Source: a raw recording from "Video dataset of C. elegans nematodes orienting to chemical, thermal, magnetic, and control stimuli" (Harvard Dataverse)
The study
The authors film groups of wild-type C. elegans on agar in chemical, thermal or magnetic gradients or fields and in control conditions, and track animal centroids to compare migration strategies.

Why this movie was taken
It is one of many assays, an internal control for the magnetic ones: coils cancel the Earth's field in the arena. Nominally 20-30 N2 day-1 adults are placed together in a droplet at the centre of a 10 cm agar square; they can crawl away only once it is absorbed, at an unrecorded time. Single greyscale USB-microscope view, no fluorescent marker; worms are small bright curves that merge when clumped and may leave or re-enter view. Only the central ~36 mm is seen, roughly 56 µm/pixel (inferred). 360 frames, 5 s apart, about 30 min (inferred; no timestamps). Undulations are not resolved. Assays were randomly rotated. Background subtraction and dimming of static features also dim worms that stay put nearly throughout and leave dark halos around clumps. Fixed lines, dots or crosses are taken to be plate features, reflections or pen marks of unknown meaning.

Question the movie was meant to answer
With the magnetic field cancelled, do the worms move from where they were placed, when, and is there any common direction?

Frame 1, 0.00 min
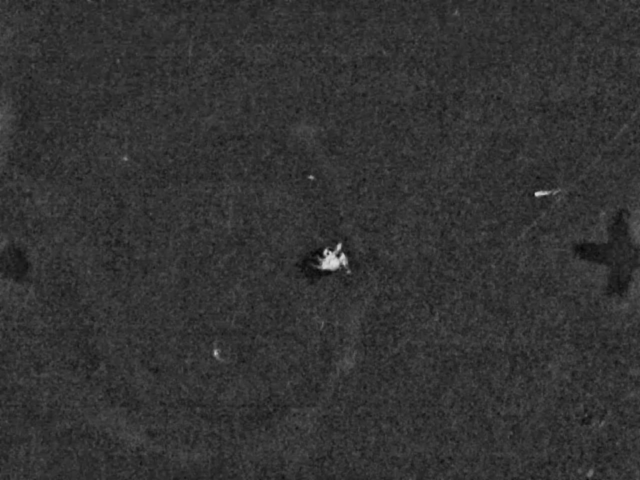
The system is a group of young adult C. elegans, each about 1 mm long, released together on agar. A worm crawls by passing waves of body-wall muscle contraction along its body, driven by motor neurons, while a thin water film presses it onto the gel and gives it grip. In a droplet, it can only swim, and surface tension holds it in. Once free, worms alternate forward runs with reversals and sharp turns, and sensory neurons bias these to steer. Other work proposed that the AFD neurons allow magnetic orientation, though that claim is contested. Here the Earth's field is cancelled, so any shared heading would have to come from another cue, such as residual temperature, humidity or odour gradients, or from chance.

At the start, most of the worms are probably still at the release point, packed into a mass about 2 mm across in which individuals cannot be counted. Slender, body-like projections and a small loop at its edge suggest worms extending or curling outward, but one frame cannot show whether they are leaving or still held by liquid. A small curved object a worm's length or so in size, well away from the mass, could be an early leaver or a plate feature; only movement will tell. No dispersal or common direction is evident yet.

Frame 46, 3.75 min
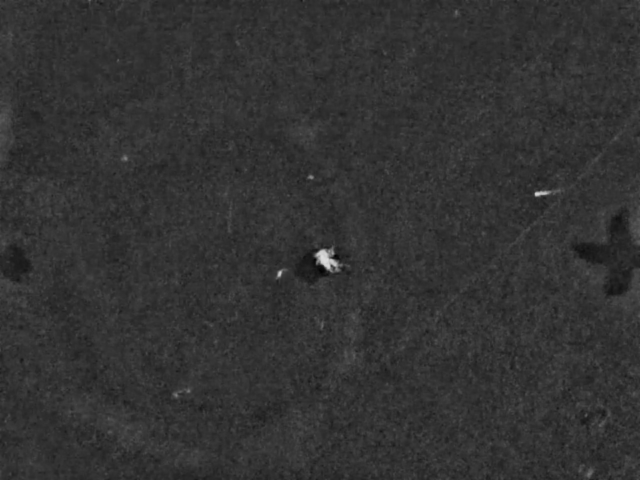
Two worms are already crawling freely, and others are starting to get loose from the group. The small curved object noted earlier is an early leaver: it changes posture and ends about 3 mm from where it began, farther from the group. It travels in bouts, with two shifts of about 2 mm separated by drift partway back and then near standstill, as expected if runs alternate with reversals or pauses, though turns are not resolved.

A second worm shows what an unhindered exit looks like. It detaches beside the mass near 1.8 min and keeps going, covering over 10 mm in the next 40–45 s (about 0.25 mm/s, a sustained forward run), passing 2–3 mm from the early leaver and leaving view on the same side by about 2.6 min. At least part of the boundary can therefore be crossed.

The main mass stays about 2 mm across but keeps changing outline, so its worms are active yet held together. Residual liquid and capillary forces probably hold them; N2 adults are not strongly social. Another body is about 2.5 mm out by 3.75 min. All three lie on one side of the group, but so few exits cannot show a common heading.

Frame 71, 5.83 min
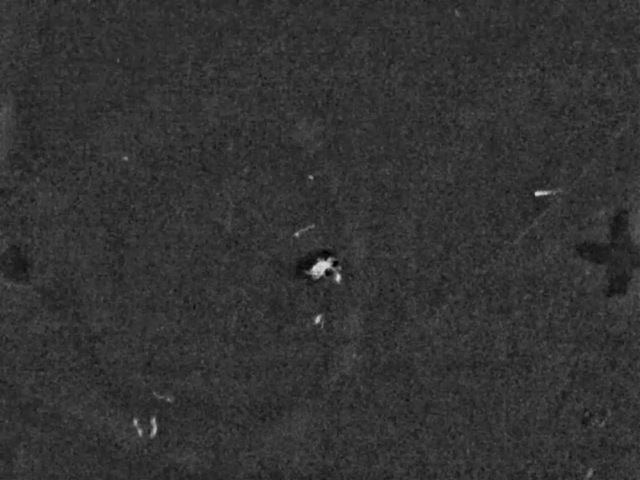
Escape from the group is now a trickle of single worms, while most remain held. The worm last seen about 2.5 mm out sets off fast, covering about 4.5 mm in the next 20 s (roughly 0.2 mm/s, as in a sustained forward run), then stalls, backtracks about 1.5 mm and goes on. Another leaves by 4.67 min and follows nearly the same route. Meanwhile the early leaver, about 12 mm from the release point, changes posture but shifts under 1 mm until about 5 min, suggesting reversals, turning or local search. Both newcomers reach it by 5.2 min, and at 5.83 min three worms lie in that area, two side by side; merging hides who is who. They may share a cue or a trail, or have met by chance. A further worm enters at the lower edge near 4.3 min and turns back out, so some leavers probably return.

Other sides of the group have been less productive: a body that appears opposite at 5.17 min is back at the mass within about 15 s, and by 5.83 min worms lie only 2–3 mm out on two further sides. One was probably the worm stretching from the mass at 5.50 min. The mass stays about 2 mm across but looks more ragged, so its hold is probably weakening as liquid soaks in.

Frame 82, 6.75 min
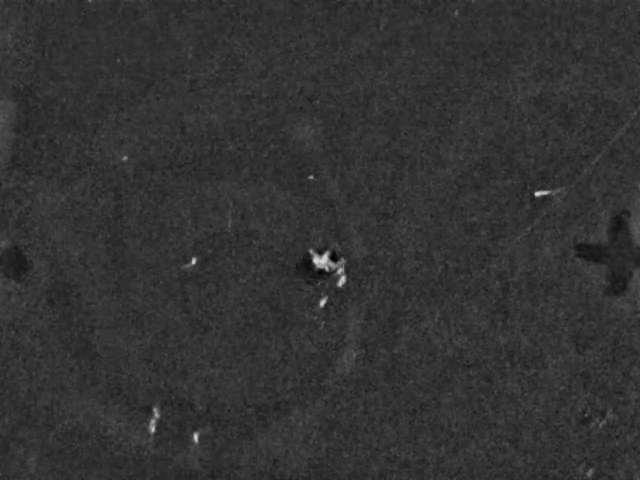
Crawling has become run-and-turn exploration, while the held group is coming apart. The worm that had just left runs about 5 mm in 20 s (roughly 0.25 mm/s), stalls, comes back about 2 mm over 10 s, then sets off on a new heading at a similar speed, reaching about 8 mm from the group. A reversal followed by a reorienting turn would fit, though neither is resolved.

In the distant cluster, one worm hardly shifts, probably dwelling. A neighbour that had moved over 3 mm away returns to lie beside it by 6.33 min, and a further worm enters across the lower edge. This looks more like local search with re-encounters than shared travel onward.

The main group shows gaps and separable bodies, with two or three trailing out by 6.75 min, so capillary hold is probably failing. Some worms seen just outside vanish within seconds and may have rejoined it. The far leavers occupy one half of the arena, on bearings about 45° apart; so few worms cannot establish a common direction.

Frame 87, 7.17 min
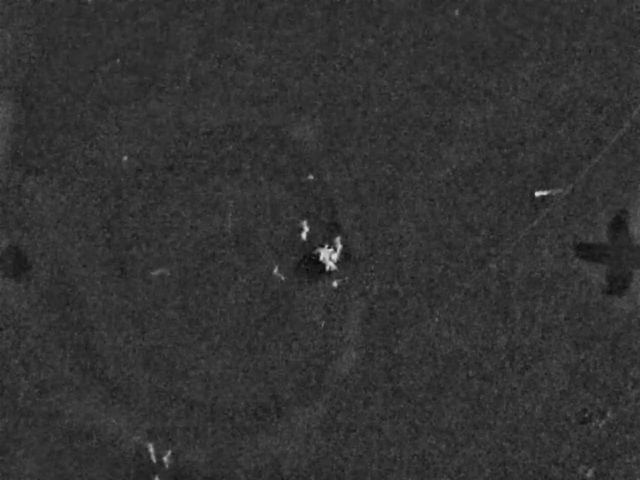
Several worms are now free, but they keep turning back or circling, so being loose does not yet mean leaving. The lone runner drifts about 2 mm toward the group over 10 s, then heads outward again at about 0.25 mm/s, better explained by a reversal and reorientation than by a steered course.

Beside the mass, one worm goes out about 3 mm, then arcs around rather than away. Another probably rejoins the mass by 7.08 min. A new body breaks out on another side by 7.17 min. The worms still held keep rearranging, so liquid is probably loosening its grip unevenly.

In the distant cluster, a worm, most likely the one I called dwelling, has moved about 1.5 mm farther out, so that bout has probably ended; the bodies merge in between, so identity is not certain. A neighbour loops back beside it and a third appears at the edge of view. Repeated re-encounters fit local search, a shared cue or chance. Headings reverse within seconds, so no individual is holding a steered course, although every worm far from the group is still on the same side of it.

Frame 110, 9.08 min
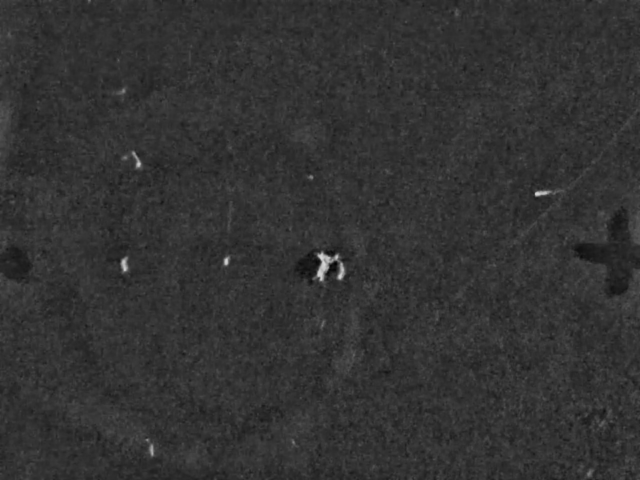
Escape is speeding up, with more worms in sustained runs. By 9.08 min four crawl about 5–15 mm from the group, besides the one still lingering in the distant cluster. The lone worm shows why running does not ensure departure: it moves outward, turns sharply by 7.8 min, comes back about 7 mm across the plate at about 0.2 mm/s, then reverses course again and leaves. This again resembles runs broken by reorientations. Another worm leaves on a different side, reaching about 7 mm by 8.17 min, but then swings through more than 90° and ends among the other leavers. Three more set out in quick succession from about 8.0 to 8.6 min; one runs some 10 mm in about a minute and leaves view at the lower edge.

The distant worm barely shifts for almost two minutes, so it has probably resumed dwelling. The remaining group opens a gap by 9.08 min and probably holds fewer bodies, fitting weaker capillary hold.

A shared side is becoming clear even though single headings wander: of about eight worms that have passed 8 mm from the group so far, all but one did so within a sector of roughly 60°. A residual cue, uneven drying, following or chance could produce this.

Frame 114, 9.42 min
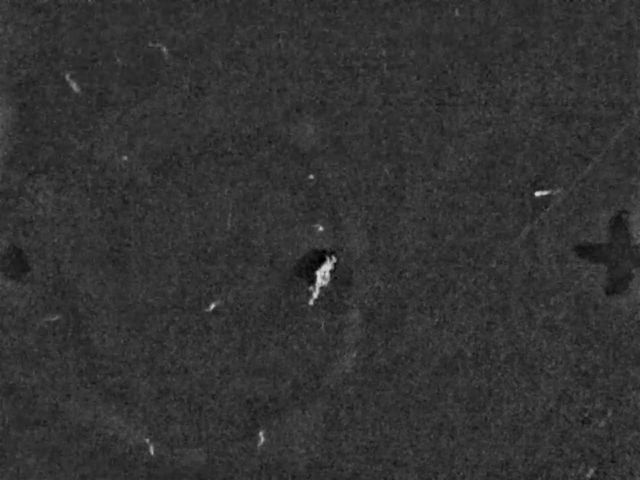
Several free worms are now in sustained forward runs, while others are reorienting. Two worms that were already far out each cover 5–6 mm in 20 s (about 0.25–0.3 mm/s) and end 15–18 mm from the group, but their headings diverge by nearly 90°. A third runs alongside one of them at first, then bends sharply onto another heading.

The worm nearer the group goes slightly outward, backs up within 10 s, then leaves at a steep angle. This is one of the clearest hints yet of a reversal followed by a turn, though its head cannot be told from its tail. Near the lower edge, another worm advances over 2 mm, stalls and partly retreats, while the distant dweller stays put.

The held group is now an uneven strand about 3 mm long and has vacated part of its usual place. One worm stretches out and detaches by 9.42 min; another briefly appears on the opposite side and probably rejoins. Capillary hold is probably failing unevenly. The worms share mostly outward travel, not a compass heading.

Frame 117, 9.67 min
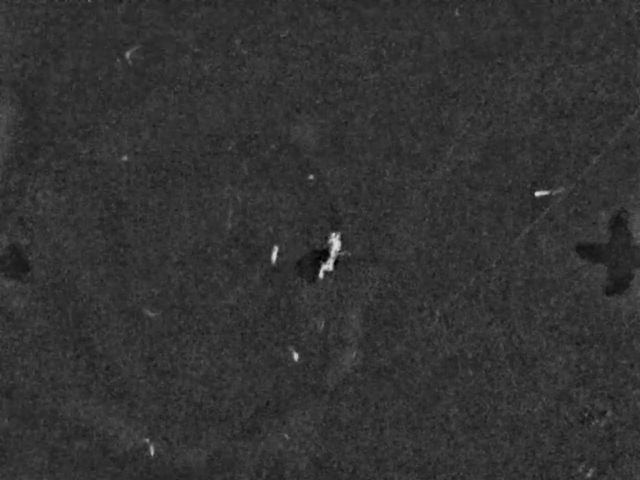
The group is shedding worms on opposite sides, and their paths diverge at once. One worm pulls free of the strand's trailing end by 9.50 min and runs about 3 mm in the next 10 s, at 0.3 mm/s or slightly more. This suggests it now has full traction in a thin film. The worm already loose on the opposite side travels about 3 mm in 10 s, then turns through roughly 90° or more and runs alongside the group, so outward travel is not maintained by every leaver.

Another worm continues outward steadily at about 0.23 mm/s. Near the lower edge, a worm curls into an arc and fades, perhaps turning; a far worm curves into a hook while still advancing. The distant dweller stays put.

The held worms contract into a compact knot, then extend the opposite way, with a thin body projecting sideways by 9.67 min. They now lie beside their former resting place, probably creeping within shrinking liquid. Headings differ from worm to worm, but all the free worms still lie on the same side of the arena.

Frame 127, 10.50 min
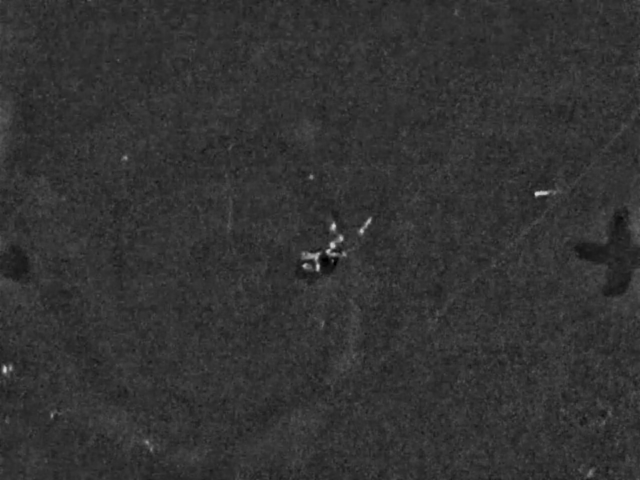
The held group is breaking up into separable bodies while worms already free run out of view. The worm that had turned beside the group now makes a nearly straight run of about 15 mm in 50 s (about 0.3 mm/s), the longest sustained outward run so far. Backward-moving bouts are usually much shorter in this species, so forward crawling is likely.

Four other free worms also head for the edges. Two leave through the lower side at about 10.25–10.35 min, one of them after doubling back some 5 mm along that edge. A third backs up about 1 mm near 10 min, then turns onto a new heading and leaves, fitting a reversal and reorientation. A fourth reaches a further edge and lingers there.

At the group, a body separates by 9.92 min and probably rejoins. Another breaks free by 10.25 min and moves out over 3 mm, but by 10.50 min it has probably turned back toward the group. The rest unfold across their former resting place, leaving gaps, so capillary hold is probably failing. The distant dweller stays put. Exit points differ, but not at random: of about eleven worms that have passed 8 mm, ten did so within one quadrant or so.

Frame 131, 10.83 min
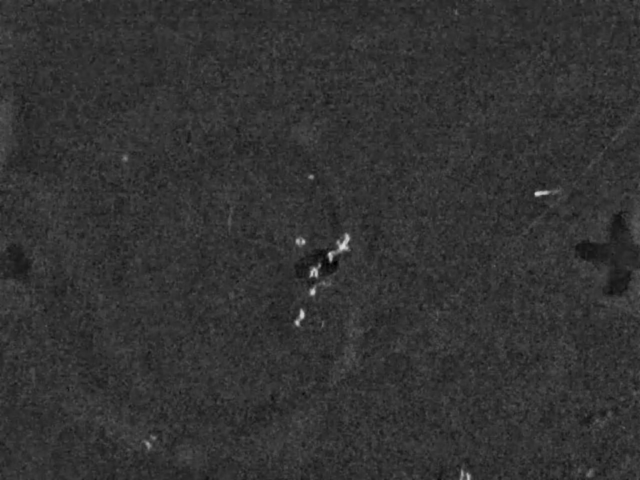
The group is now fragmenting into small clusters and single worms, though escape is still partly reversible. The worm that had separated by 10.50 min is probably the one back beside the group 5 s later, after about 1.6 mm, suggesting a reversal or sharp turn. On the opposite side, a body breaks out by 10.58 min and lingers about 2 mm away. Two bodies lie there by 10.75 min, and one is just over 3 mm out by 10.83 min.

Meanwhile the held worms briefly form a ring nearly 1 mm across, too long for one body, then separate toward opposite ends of their former resting place. Its middle is now largely vacated, so little liquid probably still binds them. A tightly curved worm appears outside on a third side; a deep turn would fit, but its origin is unclear.

Worms near one edge leave view, while another enters at the lower edge, too far out to be a fresh release. The distant dweller barely shifts. Exits, returns and re-entry still show no common heading.

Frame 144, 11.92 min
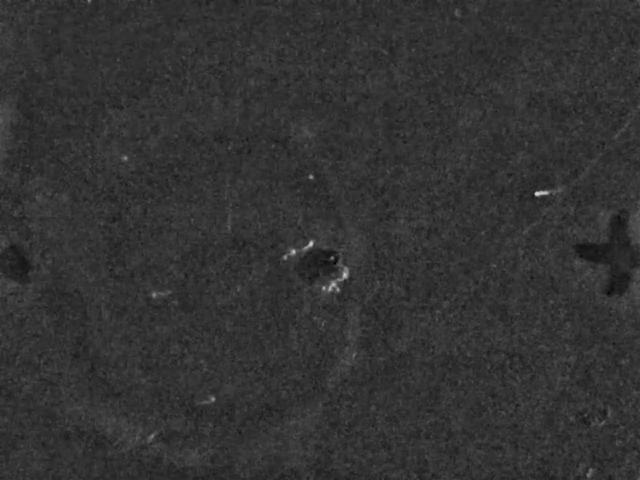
Release now comes as a short burst from one side of the group. The worm waiting about 3 mm out breaks its pause after 11.00 min and runs about 3 mm in 10 s. Two more follow on that side by 11.33 min, so drying has probably freed this margin. Three worms leaving together through one exit could share a residual cue or a trail, but staggered release alone would suffice.

Their tracks then fan out. The lead worm keeps going and leaves view at the lower edge by about 11.5 min. The second swings sharply sideways, then nearly stalls by 11.92 min, while the third heads sideways, pauses and resumes at about 0.25 mm/s. These fit runs broken by pauses and reorientations.

The remaining worms largely vacate the centre, spreading along its margin; by 11.92 min two strands lie on opposite sides. They may be following a wetter rim, or simply pulling apart. The distant dweller hardly moves. Single headings still wander, but the bias in departure is now strong: 13 of about 14 worms that have passed 8 mm did so within roughly one quadrant. With the Earth's field cancelled, a residual odour, humidity, thermal or light cue, tilt, uneven drying or following are likelier causes than magnetism.

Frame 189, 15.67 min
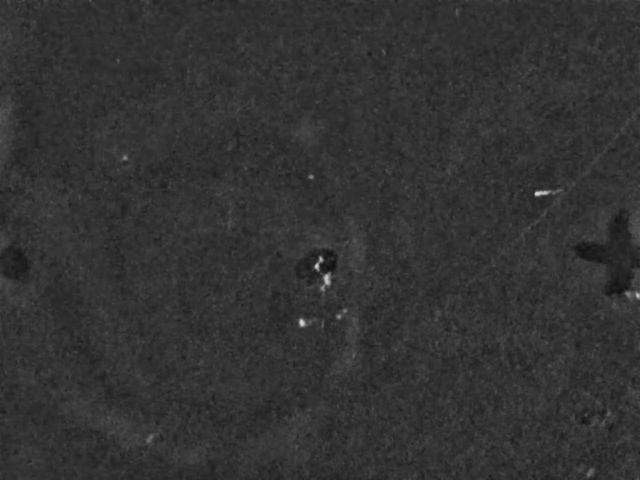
The release point no longer holds the worms. By 12.50 min they lie mainly around its margin, and at 15.00 min the centre is empty. Bodies cross it again by 15.67 min, so probably little liquid remains to trap them, and some worms now come back by crawling: one turns at about 6 mm and another at nearly 8 mm, and both return to within about 3 mm of the site. I had put most of the lingering down to capillary hold; some is probably local search. Recently unfed C. elegans turn often near where they last met food (PMC4358340), and odour from the droplet could also attract them.

Others disperse. At 13.83 min two worms about 4 mm out pass each other, one returning and one setting off at about 0.2 mm/s to reach 17 mm by 15.00 min; further worms run off on two other sides, while some that had left view wander along the opposite edge. The clear departures are now widely spread, so the earlier one-sided bias weakens.

The distant dweller holds one posture and place for minutes. That spot was empty before it arrived near 7 min, so it is a worm, quiescent or perhaps unwell.

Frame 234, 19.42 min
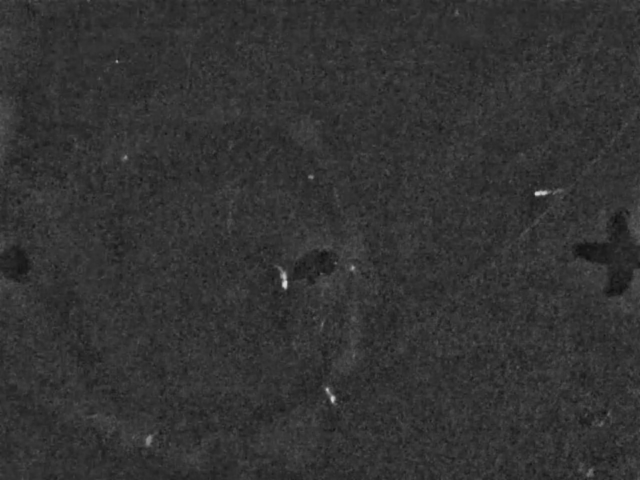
The release point is now a place that a few free worms keep revisiting. Some go out 3–4 mm and come back; they crawl over the old resting place several times between 16.4 and 19.3 min, and several lie along its margin at 16.92 min. With the middle vacated, capillary trapping no longer explains this well. Local search after loss of food, or odour or texture left by the droplet, is more likely, although random re-crossing could do the same.

Dispersal only slowly outpaces return. About five or six mobile worms are visible at once until nearly 19 min, often three or four of them within 5 mm of the site; then three to five remain. Elsewhere one worm crawls back inward from a far edge, shifts only about 1 mm in 40 s some 10 mm out, then moves on and leaves view by about 19.1 min, fitting a pause before renewed travel. By 19.42 min two worms, probably touching, lie beside the old site, a faint body lies on its other side, and another is about 7 mm away.

The dweller changes posture slightly near 17–18.5 min, as another worm passes within about 2 mm and perhaps touches it, but it stays in place. The few clear departures go to one side of the arena, more loosely than before.

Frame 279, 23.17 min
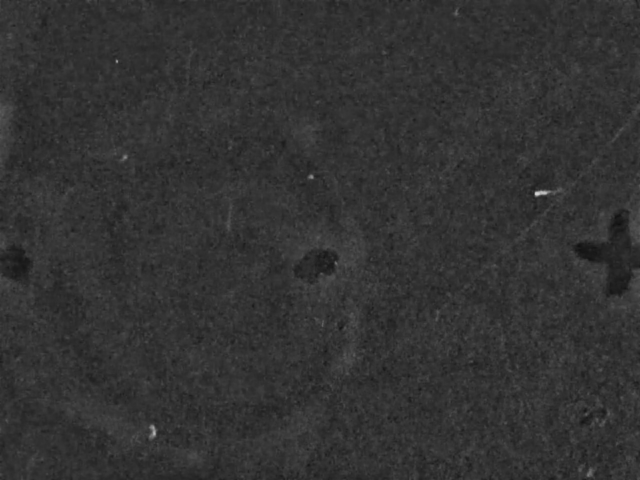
Dispersal from the release point is essentially complete within view. The bright body beside the old site was two touching worms, which part by 19.6 min. No worm is seen at the site from about 20.4 min on, so whatever drew worms back no longer holds any, and odour or local search would be expected to wane with time.

The last worms from the site leave along separate, curving paths. One runs out sideways and crosses the edge by about 21.5 min. Three others go toward the lower side and leave view between about 20.2 and 21.8 min, one after slowing and bending back. A worm that crosses the opposite half is not one of these: it enters from beyond the lower edge near 21.1 min, curves up at an average of about 0.2 mm/s, and leaves by 22.6 min (it looks double because of a reflection). By 23.17 min no travelling worm is visible, though some could return. These late exits again favour the lower side, but they are few.

The distant lingerer slowly bends into a crescent and shifts about 0.7 mm by 23.17 min, so it can still move its body: it is dwelling, or perhaps weak or injured.

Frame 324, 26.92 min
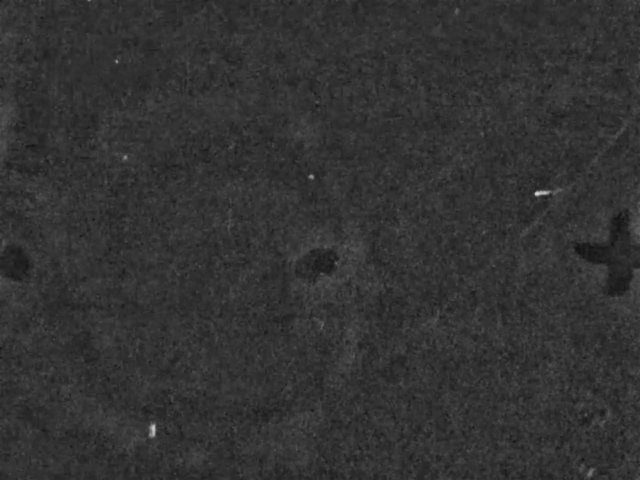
The system has settled into its dispersed state: the worms that left have stayed out of view, and only the distant lingerer remains. No travelling worm appears between 23.17 and 26.92 min. At the 0.2 mm/s or more seen earlier, a worm crossing the whole view would need up to about 3 min, so a long transit should have been caught; only brief clips of the edge could be missed. The release site also draws no returns (its dark patch is a processing trace, not a body). In other work, unfed worms shift from local search to longer-range dispersal over roughly 15–20 min, which would fit, but the empty view cannot separate this from simple spreading.

The lingerer unbends from its crescent into a short, nearly straight bar by about 25 min, then barely changes, shifting less than half a body length overall. This supports a living worm that is nearly quiescent, perhaps weak or injured. With no travellers in view, this interval offers no new evidence on heading.

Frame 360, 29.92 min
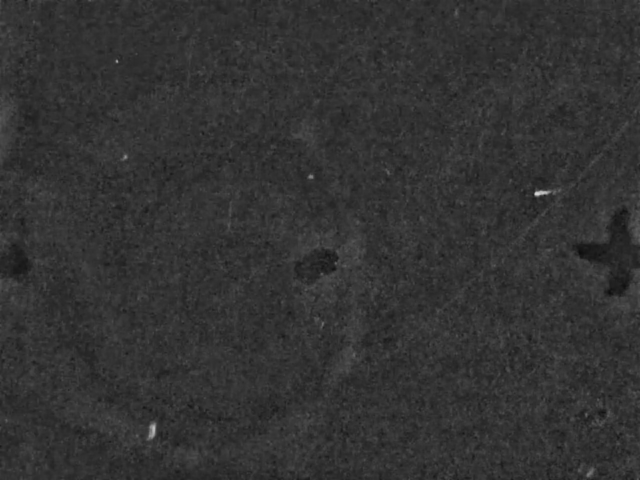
The dispersed state persists to the end of the recording: no worm visibly travels or returns to the release site. Brief clips of the edge could be missed, but a crossing of the whole view should have been caught. The residual odour, if any, no longer draws worms back, or those that left are simply too far away to meet it.

The distant lingerer stays in place but bends slightly, from a nearly straight bar at 26.92 min to a shallow curve from about 28.9 min onward. The change is small but persists, so its body-wall muscle probably still works without producing crawling. Quiescence, weakness or injury remain possible.

Over the whole movie, the worms did leave: about eight had passed 8 mm from the site by 9 min, six more by 12 min and some nine more by 22 min, probably as liquid released them and local search gave way to longer runs. Single headings wandered and often reversed, yet the departures were not evenly spread: about 20 of 23 passed 8 mm on one side, most tightly so before 12 min. One plate of interacting worms cannot show the cause, and a cancelled field gives no reason to call it magnetic.

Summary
C. elegans crawls by passing waves of body-wall muscle contraction along its body, gripping the agar through a thin water film, and explores by alternating runs with reversals and turns. Here the droplet probably set when each worm could begin. At 0.00 min most worms formed a mass about 2 mm across, probably held by capillary forces, with one early leaver already out. Until about 8 min worms trickled away, and some turned back. From about 8 to 12 min the mass broke into strands and separate bodies, while free worms made runs of about 0.2–0.3 mm/s, some ending in sharp changes of heading. Between 12.50 and 19.42 min worms lay around the vacated centre, crossed it, or went out a few millimetres and came back, so crawling back, not only trapping, kept some nearby. Dispersal then won: the site was empty of worms from about 20.4 min, and the last traveller left view near 22.6 min. One distant worm stayed, bending slightly but hardly moving.

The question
The movie answers this partly. That the worms moved is clear: compare the mass at 0.00 min with the scattered bodies at 15.00 min and the empty site at 29.92 min. Timing is fairly clear: about eight worms had passed 8 mm from the site by 9 min, 14 by 12 min and 23 by 22 min, although the time of droplet absorption is unrecorded. As for direction, single worms wandered and reversed, but departures were one-sided: about 20 of 23 passed 8 mm on the same side, 13 of the first 14 within roughly one quadrant, with a broader spread after 12 min. Two other control assays with many leavers, one field-cancelled and one sham-current, showed no such bias by the same count, so it is probably peculiar to this plate. Earlier work reported random migration with the field cancelled (PMC4525075), and worms sharing a plate can interact and are not independent replicates (PMC5898909). Re-entries blur the count of individuals, and the cause is not recorded.

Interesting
First, worms that could crawl revisited the release site (15.67–19.33 min). This could be local search after food loss, which lasts about 15 min in other work (PMC4358340), attraction to droplet odour, or chance re-crossing. I am fairly sure of the returns, unsure of the cause. Comparing washed worms, worm-free droplets and odr-10 or tax-4 sensory mutants, against simulated random re-crossing, would help.

Second, a worm that settled about 13–14 mm out by 7.17 min stayed to the end, and others passed close by (7.17 and near 18 min). It could be dwelling, injured, or sitting on a local cue, and the visits could reflect that cue or chance. It can be followed as one body, and its bends show it is alive. Gentle touch, then removing it and watching the spot, would test this.

Third, the shared side of departure appeared without a magnetic field. Single worms off food can keep a direction for tens of minutes, but in that study without a shared sector bias (PMC3818405). Uneven drying, following (two leavers took one route near 4.8 min, three left by one side by 11.33 min), tilt, light, warmth or odour could each align a group; I cannot rank these with confidence. Rotating the plate mid-assay, imaging the liquid edge and releasing worms singly would separate them.

